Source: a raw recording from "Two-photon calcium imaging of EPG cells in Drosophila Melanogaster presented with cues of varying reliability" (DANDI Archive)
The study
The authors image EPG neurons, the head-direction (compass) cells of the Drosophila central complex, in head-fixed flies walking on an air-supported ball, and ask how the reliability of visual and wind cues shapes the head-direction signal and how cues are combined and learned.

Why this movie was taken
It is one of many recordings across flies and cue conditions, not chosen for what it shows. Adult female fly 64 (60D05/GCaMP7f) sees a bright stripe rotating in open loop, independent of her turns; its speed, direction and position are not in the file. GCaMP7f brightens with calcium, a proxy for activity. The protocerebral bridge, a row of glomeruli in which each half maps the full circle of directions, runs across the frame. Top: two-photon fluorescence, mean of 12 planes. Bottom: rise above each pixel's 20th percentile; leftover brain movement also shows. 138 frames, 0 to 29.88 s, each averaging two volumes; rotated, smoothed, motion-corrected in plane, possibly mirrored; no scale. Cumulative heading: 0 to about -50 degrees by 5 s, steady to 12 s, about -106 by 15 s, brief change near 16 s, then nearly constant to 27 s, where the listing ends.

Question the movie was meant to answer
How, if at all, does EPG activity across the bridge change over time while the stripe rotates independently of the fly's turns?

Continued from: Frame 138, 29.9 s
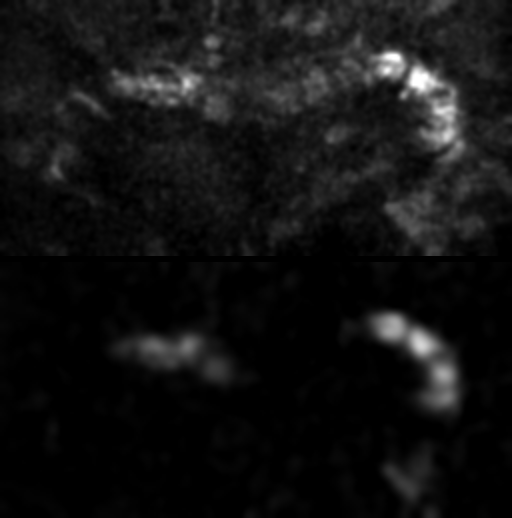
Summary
EPG neurons hold the fly's heading as one activity bump. From other work, local excitation and broad inhibition sustain it, self-motion shifts it, and visual ring neurons tie it to landmarks. Each bridge half maps the full circle, so one heading usually appears as two patches [PMC9477501], or more when it straddles the wrap point.

From the start each half held one matched patch close to the wrap point. The bump edged about 30 degrees by 2.5 s as she turned by about as much, leaned back by 3.3 s, then flattened. It switched across the wrap between about 5 and 6.3 s, slipped back briefly at 7 s, then travelled from the outer end inward in the stronger half and from the midline outward in the other. It stalled near 9 s, stepped on by 10.5 s, and began its second crossing near 14.2 s. It settled by 17.9 s, held from 20.5 to 21.4 s, jumped at 22 s and narrowed by 22.7 s. The third crossing began near 26.4 s, and the bump was moving inward again by 29.9 s. New glomeruli joined beside active ones as trailing ones faded, probably through local excitation and inhibition.

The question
The movie clearly answers how activity changes. A single bump travels about 900 degrees, two and a half laps, in one net direction. The two halves give the same travel, which a depth shift explains poorly. From about 6 s the pattern repeats every 11.8 s, an average near 30 degrees per second, despite stalls, quick steps and changes in width.

It only partly answers why. The travel far exceeds her listed turn of about 106 degrees, and most came while her heading was nearly constant. Her turn at 12 to 15 s did not visibly speed the bump or break the rhythm. In another open-loop recording of this fly the bump circles the opposite way about every 3.8 s, also while her heading is steady, and in another fly the pattern repeats about every 2 s. Fixed rhythms that differ between recordings favour the rotating stripe over spontaneous drift. Without the stripe's trajectory, tracking accuracy and delay cannot be judged.

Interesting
1. The bump stalls and steps at matching compass positions on successive laps, as near 9 to 10.5 s and 20.5 to 22 s. Some positions may hold activity longer, glomeruli may be sampled unevenly, or the stripe may move unevenly. I am sure of the recurrence and unsure of the cause. Rotation at several known speeds in both directions, and darkness, would test this.

2. The first crossing may be a catch-up. Set against the later laps, the bump lingers about two seconds too long near the wrap, then covers nearly 90 degrees in about 0.9 s, roughly three times its average pace, and is on schedule by 6 s. The delay ends about when she stops turning, so self-motion may have held the compass against the stripe. This is one event and a guess; open-loop rotation with and without turning would test it.

3. Old and new sides of the wrap overlap for over two seconds in the second and third crossings, while a trailing signal fell by more than half within 0.4 s at 19.4 to 19.8 s. The old neurons probably kept firing. Wrap geometry could also make the bump look broader, so I am moderately sure. Imaging the ellipsoid body, where the ring is continuous, or recording EPG voltage would test it.

4. One bridge half is usually dimmer, and the same few glomeruli stay dim on every lap. That favours uneven expression or sampling over a change in activity. A second, calcium-insensitive fluorophore and more flies would test it.

